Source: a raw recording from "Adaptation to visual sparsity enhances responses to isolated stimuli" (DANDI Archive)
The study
The authors use two-photon imaging of genetically targeted neurons in the optic lobe of living, head-fixed Drosophila viewing light and dark patterns. They ask whether and how ON (brightening) and OFF (darkening) motion-vision pathways adapt to stimulus sparsity, i.e. whether contrast changes are rare and isolated or dense.

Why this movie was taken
It is one of many recordings, made across several cell types to compare their responses to such stimuli. Here a SPARC-labelled subset of direction-selective T4/T5 neurons expresses GCaMP6f (brighter = more calcium) in a female aged 2-7 days (nSyb-PhiC31; R59E08 SPARC-I-GC6f; R42F06). Top: background-subtracted fluorescence. Bottom: change from each pixel's clip median (grey none, white brighter, black dimmer). One optical plane; first minute (0-59.69 s) of a 17 min recording; 195 frames, each averaging 4 raw frames, about 0.31 s apart at the stated 13 frames/s (the file also gives a conflicting rate of 3). Stimuli, their times and the spatial scale are not recorded. Images are smoothed; alignment jumps were undone in 6 raw frames. Speckle is photon noise; paired black and white edges may be tissue motion, faint stripes stray stimulus light. Orientation may be rotated or mirrored. The clip was not chosen for its content and may be uneventful.

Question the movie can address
Does calcium change in the labelled neurons during this minute, where, when, and for how long?

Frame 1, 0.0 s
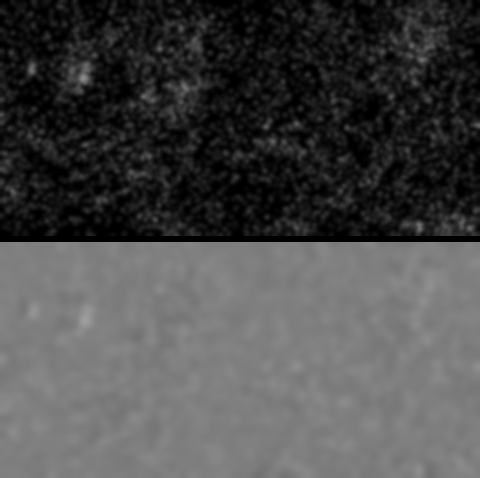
T4 and T5 neurons are the first direction-selective cells in the fly's ON and OFF motion pathways. From other work, T4 dendrites in the medulla compare brightening signals from neighbouring points in visual space, T5 dendrites in the lobula do the same for darkening, and both send axons to the lobula plate, sorted into four layers by preferred direction. Motion in the preferred direction depolarizes them, calcium enters, and GCaMP6f brightens. SPARC switches the reporter on in only a random fraction of these cells, so sparse neurites can be told apart. The experiment asks whether their responses adapt when contrast changes are rare or dense.

At the start most of the labelled arbor is near its resting calcium level: fluorescence is faint and patchy, and most of the tissue matches its own clip median. One compact neurite patch, and a smaller spot beside it, are brighter than their medians, so calcium there is probably raised, perhaps in terminals or dendritic branches of one or two cells. A small tissue shift could contribute, and a single frame cannot show whether this is the tail of a response, spontaneous activity or a reply to a stimulus. Other dim patches sit near baseline, probably labelled but quiet neurites. The plane's neuropil layer cannot be identified.

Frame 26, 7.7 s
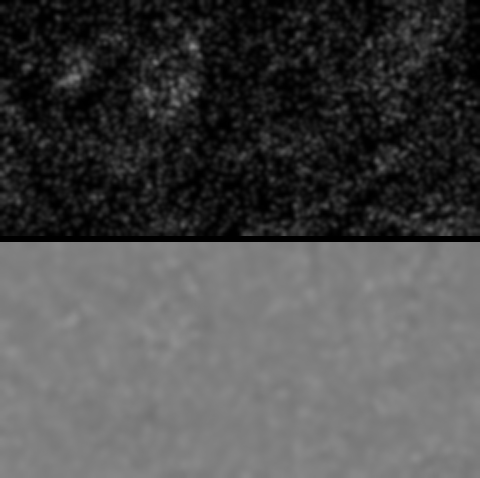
The labelled T4/T5 neurites stay close to resting calcium over these 7.7 s. The compact patch and small spot that started above their medians are back near baseline by 1.2 s, with no comparable rise afterward. That quick return would fit the end of a small calcium transient, since GCaMP6f signals usually fall within about a second once entry stops and calcium is pumped out and buffered, but a slight tissue shift or photon noise could look the same.

The compact patch and the broader one beside it remain visible throughout, so their fluorescence is mostly a stable baseline from indicator-filled neurites, not ongoing activity. The broader patch now looks marginally brighter than its median, but no more than the frame-to-frame flicker. The neurons were probably either not driven by preferred-direction motion within their receptive fields or responding too weakly to detect; without stimulus times, this quiet says nothing about adaptation.

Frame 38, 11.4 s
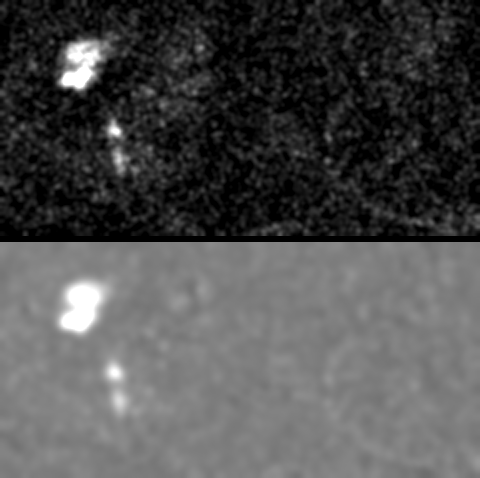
The labelled neurons leave rest and raise calcium, so their earlier quiet was not a failure of cells or indicator. From 9.2 s calcium rises in a thin process that bends sharply and runs into the broader patch, probably one neuron's arbor and its connecting neurite. A short neurite on the far side brightened faintly just before. The compact patch follows only about 0.3 s later: it starts at 9.5 s, holds a modest plateau from 9.8 to 10.5 s and dips at 10.8 s, as the L-shaped response fades.

At 11.1-11.4 s the compact patch surges to more than twice that plateau and two beads below it light up, while the broader patch stays near baseline. The beads are probably swellings, or in-plane stretches, of the same cell's neurite. The compact patch's second rise has no counterpart in the L-shaped neurite, which points to at least two cells driven differently, perhaps by a stimulus crossing neighbouring receptive fields or moving in different directions. The compact patch was already visible at rest, and strong brightening without matching dark edges argues against tissue movement. Without stimulus times, spontaneous activity remains possible.

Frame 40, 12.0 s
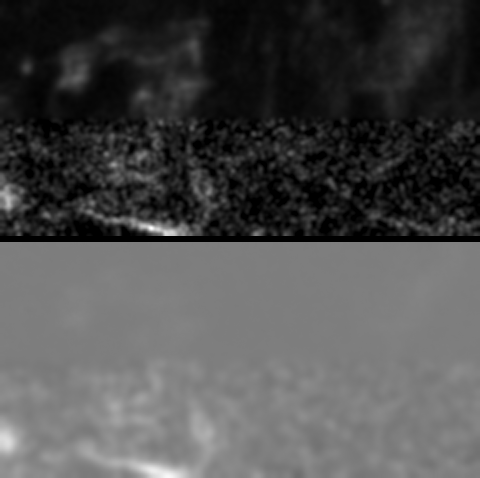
The compact patch's calcium surge is already subsiding: by 11.7 s its excess fluorescence has halved and its beads are dimmer too. Halving in 0.3 s is only a little faster than the 0.43 s half-decay reported for GCaMP6f in fly larval motor terminals after strong stimulation (PMC4846379), so the end of calcium entry can account for most of it. By 12.0 s the upper half of the field is nearly noiseless and flat against the median, so it appears filled in after the alignment correction; the patch's apparent return to rest there cannot be trusted.

In the lower half, other neurites brighten. A thin oblique process and a spot at the field's edge appear faintly at 11.7 s and strengthen in place by 12.0 s, with a fainter meshwork and short neurite between them. Calcium is probably rising in further T4/T5 cells as a stimulus reaches their receptive fields, because the same structures grow over two successive frames and the tissue had shifted only slightly at 11.7 s. A different depth entering the plane just when alignment fails cannot be excluded.

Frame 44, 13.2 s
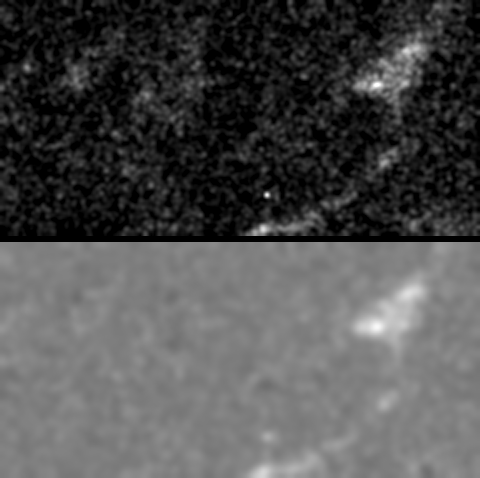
A labelled neurite at the tissue margin and a terminal-like patch on the far side brighten in sequence while the original patches sit near baseline. The marginal neurite is bright at 12.3-12.6 s and dims by 13.2 s. Meanwhile, a thin oblique continuation and a bead appear, and by 13.2 s a branched patch with a short stalk surges where only faint resting fluorescence lay. The path suggests one T4/T5 axon and its arbor, though gaps leave the link unproven.

Raised calcium after preferred-direction motion is plausible for the patch. The order is harder to explain within one cell, because depolarization should spread along a neurite in milliseconds, not about a second. Two cells driven in turn would fit better; a drifting neurite is less likely, because the tissue moves only slightly here and the patch rises over fluorescence already in the plane.

The edge spot and oblique process of 12.0 s do not vanish at once. The spot fades by roughly half per step to 12.6 s and reaches rest by 13.2 s, and the process dims with a faint tail, as expected when calcium is cleared from GCaMP6f-filled neurites. The compact patch, properly imaged again, really is near rest.

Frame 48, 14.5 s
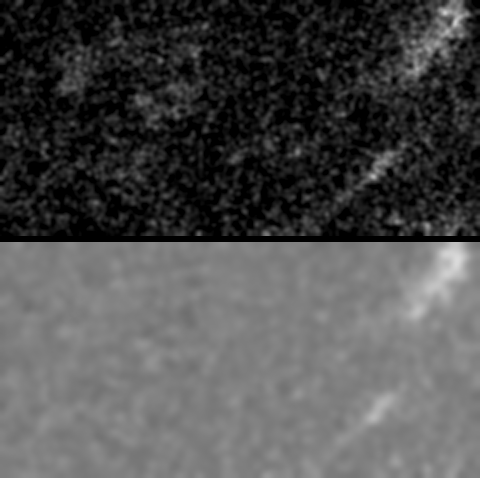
The terminal-like patch reaches its peak and then subsides, while the oblique neurite beside it brightens later. The patch is brightest at 13.5-13.8 s and clearly dimmer by 14.2-14.5 s, about right for a brief GCaMP6f transient as calcium is cleared. The oblique neurite grows from a bead into a rod by 13.8 s, is strongest at 14.2 s and then weakens, as the marginal neurite fades out.

The patch does not simply fade in place: its stalk and inner branches dim while tissue nearer the field edge rises at 14.2-14.5 s, so the active zone moves outward by about the patch's own length. The tissue itself shifts far less than that, the original patches stay put, and both parts of the terminal were already faintly visible at rest. This favours calcium rising in neighbouring cells, or neighbouring terminals, in turn. In this retinotopic tissue, a stimulus sweeping across adjacent receptive fields would produce such an order, though without stimulus times that remains an inference.

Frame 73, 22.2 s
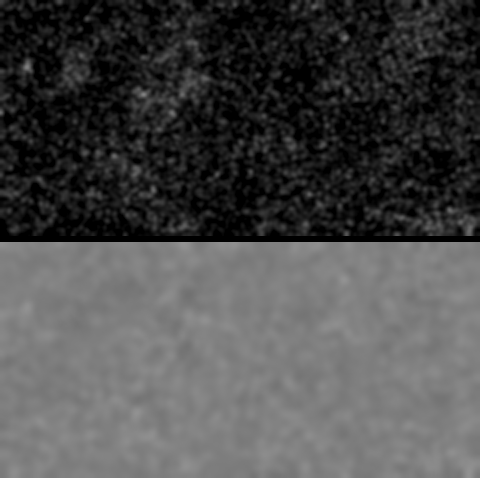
The labelled T4/T5 neurites return to resting calcium and mostly stay there. The terminal-like patch and the oblique neurite, both still raised at 14.5 s, are close to their medians by 15.7 s, and the outer part of the terminal by 16.0 s. Afterward nothing sustained exceeds the flicker, apart from a weak, single-frame brightening of that outer part at 18.8 s. A fall within 1-1.5 s fits GCaMP6f reporting calcium clearance once entry stops.

Faint fluorescence persists where the terminal-like patch was, as in the two original patches, so that arbor remains in the plane and its dimming mainly reflects falling calcium. The oblique neurite is too dim to see in single frames, but over these quiet seconds together its resting fluorescence still runs along the same line at about three times the level beside it. It too stays in the plane, so its rise and fall were probably calcium rather than drift.

Activity was thus confined to roughly 9-15 s, with several quiet seconds on either side. A stimulus episode could produce such a cluster, and so could a change in the fly's own activity. Silence without known stimuli is not evidence of adaptation.

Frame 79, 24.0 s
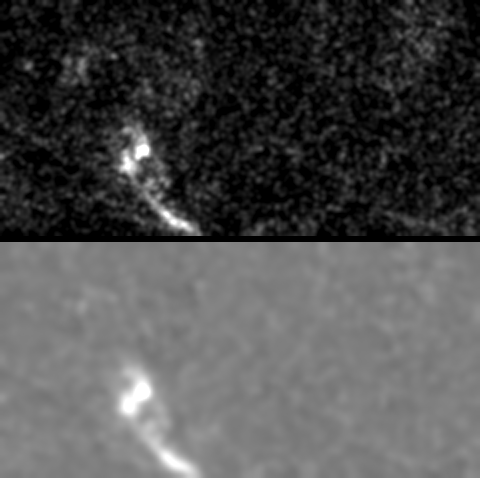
A previously silent T4/T5 arbor raises its calcium sharply, ending the quiet period. At 23.4 s nothing stands out there. By 23.7 s two swellings and a neurite leading to the field edge are bright, and by 24.0 s both are stronger and joined by a thin continuous stretch, so they probably belong to one cell. Onset of swellings and neurite within the same 0.3 s step is what one depolarizing neuron should show, since voltage spreads through it in milliseconds, and the continuing rise fits calcium entry reported by GCaMP6f.

The original patches stay in place near rest, so neither a large sideways shift nor a field-wide calcium rise explains this. The neurite looks broader at 23.7 s than at 24.0 s, however, so slight movement or a depth change may contribute. Preferred-direction motion reaching only this cell's receptive field is plausible but unproven. The swellings could be axonal boutons or dendritic branches.

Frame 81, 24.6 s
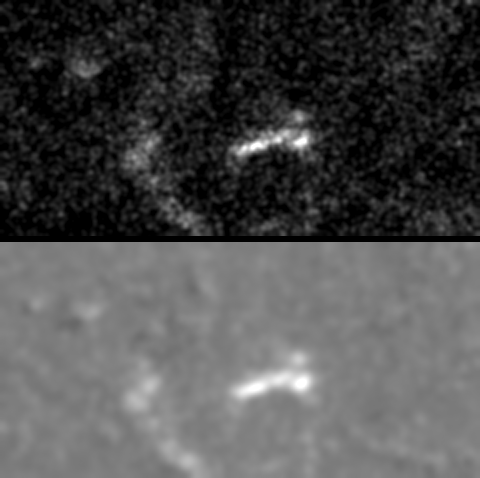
The first T4/T5 arbor loses its signal as a second neurite, separated from it by a dark gap, lights up. By 24.3 s the arbor's swellings and connecting neurite have dimmed together by about half, which fits the end of calcium entry in one cell and is close to GCaMP6f's own decay. The second neurite is a faint smudge at 24.3 s and by 24.6 s a bright process with a bead at one end. Two neighbouring cells driven in turn, as by motion crossing adjacent receptive fields, would give this order.

The brain really does move here: the whole field shifts, and by 24.6 s the displacement is about a third of the compact patch's width, turning that patch into a crescent with a dark edge beside it. The shift is mainly sideways, because the compact patch keeps its resting brightness when followed to its new place. Once it is allowed for, the second neurite falls on a thin beaded neurite that was already faintly visible during the earlier quiet seconds. Calcium rising in a neurite already in the plane is therefore likelier than a new depth being exposed. The fading arbor also looks blurred, so movement may add a little to its decline.

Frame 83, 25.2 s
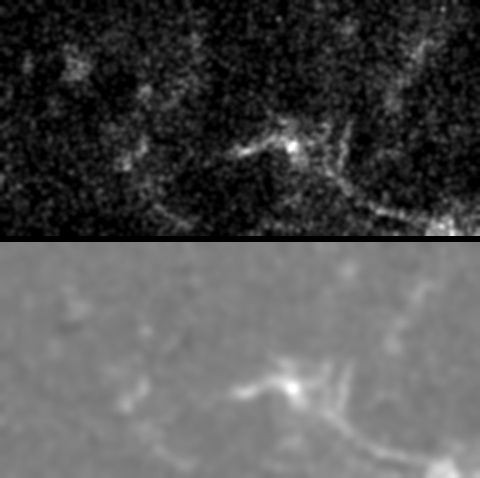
A second T4/T5 neurite peaks and begins to fade while the brain moves back toward its earlier position. By 24.9 s that neurite is brighter, with an added bead and short branches, as expected if calcium is still entering its arbor. By 25.2 s it has lost nearly half of its excess signal, which is about what GCaMP6f does in 0.3 s once entry stops.

In that same step, fine twigs appear beyond the bead, converging on a thin process that runs to a bright body at the field edge, while a diffuse strand appears farther away. The resting spots, the first arbor and the bead have all shifted slightly the same way since 24.6 s, which is direct evidence of tissue movement. Even so, the thin process and edge body, and the terminal region where the strand lies, were already visible at rest, in nearly the same places, during earlier quiet seconds. Calcium rising in neurites already in the plane therefore explains them better than a new depth, though the twigs have little resting outline to compare with. The twigs may belong to the second neurite's cell and the edge body could be a soma or large terminal, but neither is proven. The later start of the process and strand suggests further cells driven in turn.

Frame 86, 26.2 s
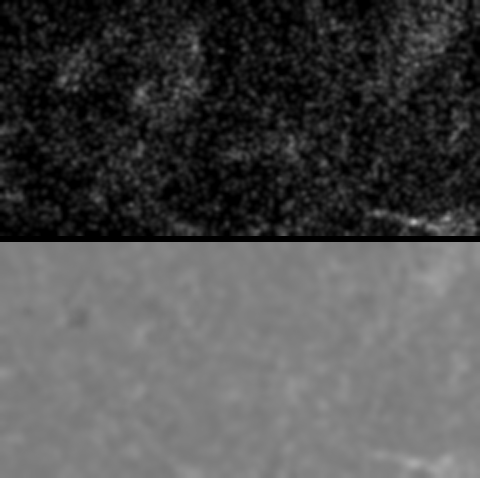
The T4/T5 neurites that lit up around 25 s lose their signal over about a second, though not all from the same moment. The second neurite and its bead, first to peak, have fallen most by 25.5 s, while the thin process stays bright and the far strand sharpens into a bent, branched neurite that peaks then. By 25.8 s all are weaker, and by 26.2 s only the stretch of process nearest the field edge and the body it reaches stand out.

The overall decline fits GCaMP6f reporting calcium clearance after entry stops, with half-times of about 0.3-0.6 s. The stagger lies mostly in when each structure peaked, at 24.9, 25.2 or 25.5 s, with a somewhat slower fall in the process and edge body. The far strand's later peak suggests a separate cell. Movement has largely ended by 26.2 s: the compact patch is slightly displaced and a little dimmer, too little to account for the loss elsewhere.

The edge body fades too but remains visible at its resting level, so it has not left the plane. Its fast fall makes my soma suggestion less likely, since somatic calcium usually falls slowly.

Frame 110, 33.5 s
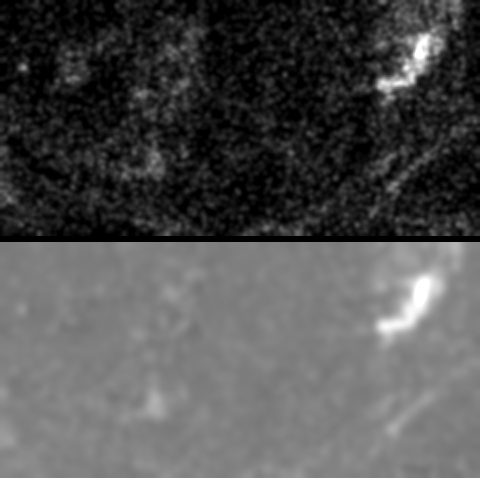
T4/T5 terminals on the far side raise their calcium in turn, from the field edge inward. The thin process left over from the previous episode is faint at 27.4 s and gone by 28.6 s, a tail that GCaMP6f clearance could explain. Before the far side responds, a short strand along the border of the broader patch brightens weakly at about 29.8-32.0 s, with peaks near 30.5 and 31.5 s. It follows fluorescence already present at rest, so one labelled neurite probably receives slow or repeated weak input.

At 32.6-32.9 s the far terminal's outer part, at the field edge, rises far above its median, with a thin process leading to it. It is fading by 33.2 s, and by 33.5 s a curved inner stretch is far brighter. Near 13.5 s the same region lit up in the opposite order, inner part first. The tissue moves only slightly here, so this points to neighbouring cells or terminals driven in turn, perhaps by stimuli sweeping in opposite directions.

Two thin oblique processes and a small patch below the broader original one also appear by 33.5 s, more weakly, so several cells are active together. A second response alone cannot reveal adaptation.

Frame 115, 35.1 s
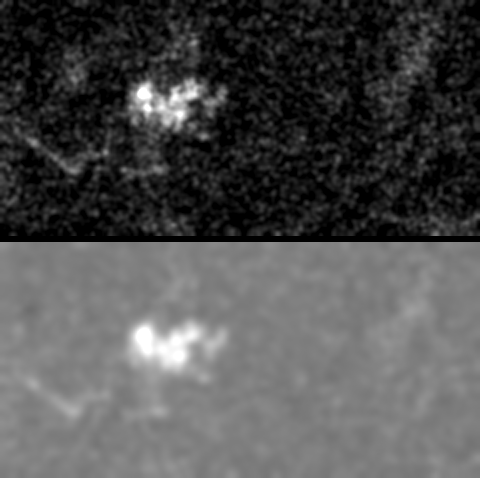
A large, lobed T4/T5 arbor now raises its calcium sharply, just after two other neurites have subsided. At 34.8 s only faint resting fluorescence lies there, at the lower part of the broader patch, and by 35.1 s clustered swellings, probably boutons or fine branches, are far above their medians. Their onset within one 0.3 s step fits calcium entry in a strongly depolarized cell. The tissue has barely moved and the arbor lies over its own resting fluorescence, so movement is an unlikely cause. A thin bent process appears too, but a gap leaves its link to the arbor unproven.

Before this, the far terminal fades over about 1.3 s, consistent with GCaMP6f clearance. Its shape changes by 33.8 s without a matching tissue shift, because its innermost part brightens as the curved stretch dims, continuing the inward order. The small patch noted at 33.5 s was the bend of an L-shaped neurite, which brightens to about 34.2 s and then fades. It resembles the process that responded from 9.2 s, so that cell is probably responding again, about 24 s later. Staggered activation could reflect a stimulus crossing receptive fields, but remains unproven.

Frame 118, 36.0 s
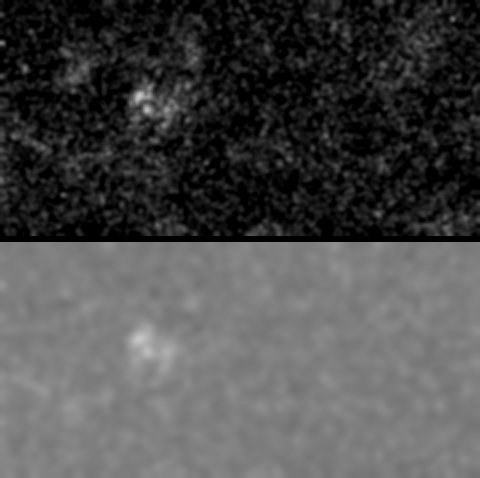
The lobed T4/T5 arbor passes its calcium peak and falls back toward rest in less than a second. Its inner swellings brighten further by 35.4 s, dim sharply by 35.7 s, and by 36.0 s stand only modestly above their medians. Two of the brightest swellings stay recognisable in the same place throughout and the tissue hardly shifts, so this looks like true calcium rise and clearance. The signal halves about every 0.3 s, close to the 0.43 s half-decay of GCaMP6f in fly larval motor terminals (PMC4846379), so calcium entry probably stopped abruptly.

The bent process also peaks at 35.4 s and then fades at the same rate, leaving a faint segment. That shared timing strengthens the case that it feeds the arbor, but the gap persists, and two cells driven together would look the same.

The arbor's outer lobes and the fine horizontal process below it already dim at 35.4 s while the inner swellings rise. With the tissue steady, they more likely belong to a neighbouring cell whose input ended sooner than to a part that slipped from the plane.

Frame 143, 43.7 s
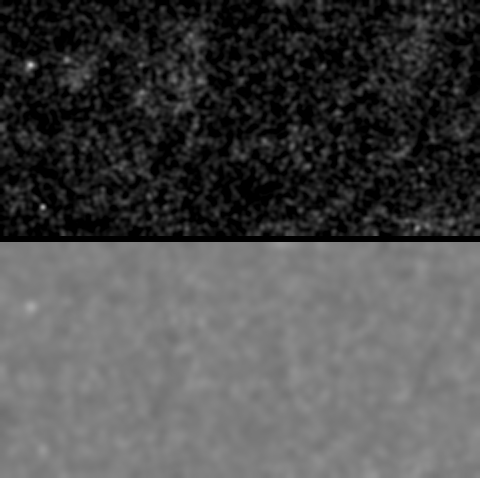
The labelled T4/T5 neurons return to resting calcium and stay there for most of these 7.7 s. The lobed arbor's remaining signal is gone by 37.2 s, completing its fall within about 2 s of its peak, as expected when calcium entry stops and pumps and buffers clear what remains. Faint fluorescence persists where its inner swellings were, so that part of the arbor stays in the plane and its decline was true calcium clearance.

The compact and broader patches stay near their medians, with only flicker. At 43.7 s two isolated points brighten, the stronger beside the compact patch, where a small labelled spot has rested since the start. It could be a small bouton, but without a connecting neurite or a second frame, photon noise is as likely.

Active episodes have begun at roughly 9, 23 and 32 s, without an obvious regular rhythm. With stimulus times unknown, this silence could mean no effective motion, and it cannot be read as adaptation.

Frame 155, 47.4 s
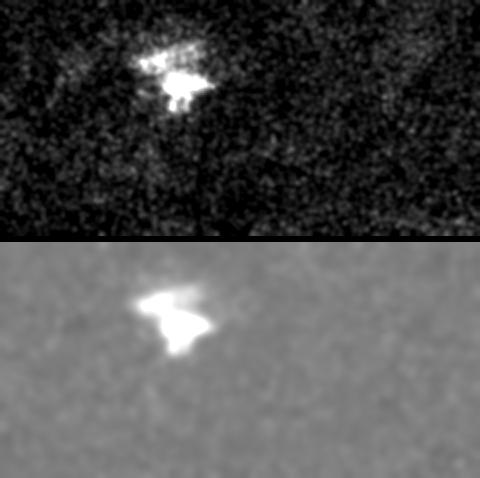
A T4/T5 arbor in the broader patch raises its calcium very strongly, shortly after a smaller far-side response ended about nine quiet seconds. At 46.8 s the patch shows only its faint resting fluorescence; by 47.4 s two large lobes with short, finger-like branches are far above their medians. They lie over that resting signal, and the compact patch stays near rest with no paired dark edge, so calcium entry into neurites already in the plane is the likelier reading. The lower lobe lies close to the part that responded near 35 s, perhaps the same cell driven again; the upper lobe could be its continuation or a neighbouring cell.

Before this, two joined swellings with a faint stalk rise on the far side from 45.8 s and peak at 46.2 s, along with the body at the field edge. They fall by half within 0.3 s, as GCaMP6f does when entry stops, and by 46.8 s only weak spots remain, some in new places. The tissue hardly shifts over this second, so those spots are more likely other fine neurites briefly active, or noise, than displaced parts of the first. A stimulus driving separate cells in turn is possible, but unproven.

The 43.7 s points did not persist, so noise is now likelier.

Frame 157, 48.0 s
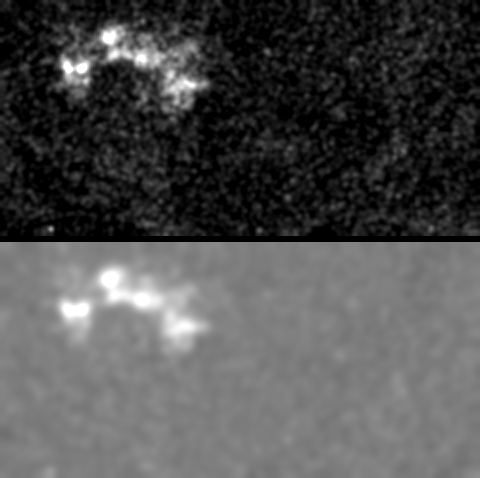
Calcium rises in neighbouring T4/T5 neurites in turn, passing from the broader patch toward the compact one in about 0.6 s. The lower lobe, brightest at 47.4 s, weakens slightly by 47.7 s as the upper lobe extends into a thick process ending in a new swelling. By 48.0 s the lower lobe is much dimmer, the process has thinned to separate beads, and a pair of beads lights up at the compact patch, which was near rest just before.

Voltage would spread through one small neurite in milliseconds, so this order suggests several cells driven one after another, as by a moving stimulus crossing adjacent receptive fields. The L-shaped neurite entering the broader patch also led the compact one at 9.2-9.5 s, by about 0.3 s. Here the tissue stays almost still, the lobe keeps its outline as it fades, and the lobes and compact patch rise over their own resting fluorescence, so drift or a tilting focal plane is unlikely. The lobe's fall to just over half in 0.3 s is what GCaMP6f shows when calcium entry stops.

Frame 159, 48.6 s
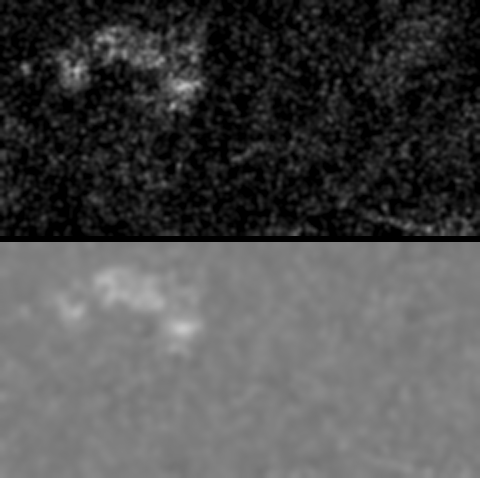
The T4/T5 neurites now lose calcium together, ending the sequence that ran from the broader patch to the compact one. The compact patch's bead pair and the upper process dim sharply by 48.3 s, and by 48.6 s both have blurred into weak, diffuse fluorescence only modestly above their medians. A fall over a few hundred milliseconds is compatible with GCaMP6f once entry stops and pumps and buffers clear calcium. The common timing suggests that effective drive ended for all of them, although a slight defocus would also dim and blur everything at once.

The lower lobe, which rose first, barely changes after 48.3 s and is now the brightest. Simple activation in turn would predict that the last neurite driven fades last, so this order weakens, without excluding, my stimulus-crossing account. The lobe may clear calcium more slowly, receive lingering input or stay better focused. A faint thin process near the far-side field edge barely exceeds its median, so it is weak evidence of another driven cell.

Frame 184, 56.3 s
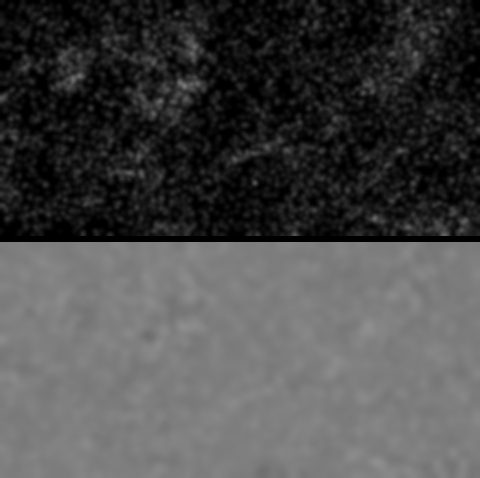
The T4/T5 neurites finish clearing calcium and return to rest, with no comparable new response in the moments sampled. At 49.8 s the broader patch, upper process and compact patch still stand slightly above their medians; by 51.1 s only a trace remains. This tail of up to 2.5 s is slower than the roughly 1.2 s falls seen earlier. Calcium pumps may need longer after such a strong load, or weak input may have continued.

The lower lobe has lost its lead by 49.8 s, so its lingering brightness at 48.6 s was brief and says little about the order of drive. Both resting patches keep faint fluorescence near their old positions, so the arbors probably remain in the plane and much of this late decline is real clearance.

Midway across the tissue, faint beads at 49.5-49.8 s lie on the thin neurite that responded near 25 s. Its signal rises only just beyond the flicker and for about half a second, perhaps a weak response of that cell. The small dark-bright pair at the compact patch at 53.8 s fits slight movement. Without stimulus times, the quiet cannot be read as adaptation.

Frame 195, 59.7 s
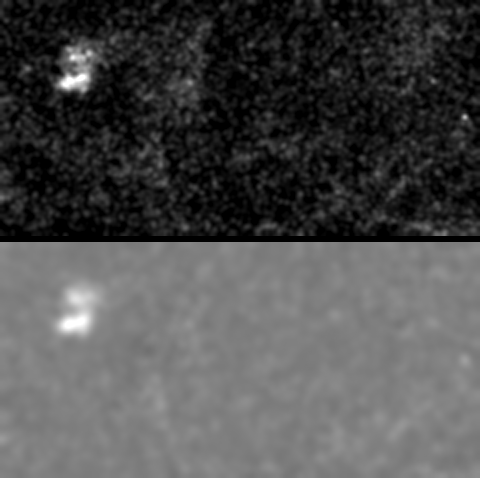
The neuron or neurons in the compact patch raise their calcium strongly as the minute ends. Two lobes climb from near rest at 58.5 s to slightly raised at 58.8 s, clearly raised at 59.1 s and far above their medians by 59.7 s. They lie over the patch's own resting fluorescence with no dark edge, and the broader patch stays near rest, so sustained calcium entry is likelier than movement. The clip ends before any fall, leaving duration unknown.

The L-shaped neurite below the broader patch responds first, more weakly: it emerges at 57.5 s, peaks near 57.8-58.2 s and leaves only a trace by 59.7 s. Here it leads the compact patch's first rise by about 1.2 s and its surge by about 2 s. In the first episode it led the first rise by only 0.3 s but the surge by a similar 2 s. It has now begun to respond at 9.2, 33.5 and 57.5 s, about 24 s apart each time, with an oblique far-side neurite brightening near it each time. That regularity suggests a recurring stimulus, although near 34 s the compact patch did not follow.

Calcium thus rose in brief, local episodes beginning near 9, 23, 32, 46 and 57 s, some mixed with movement. Without stimulus times, they cannot show adaptation.

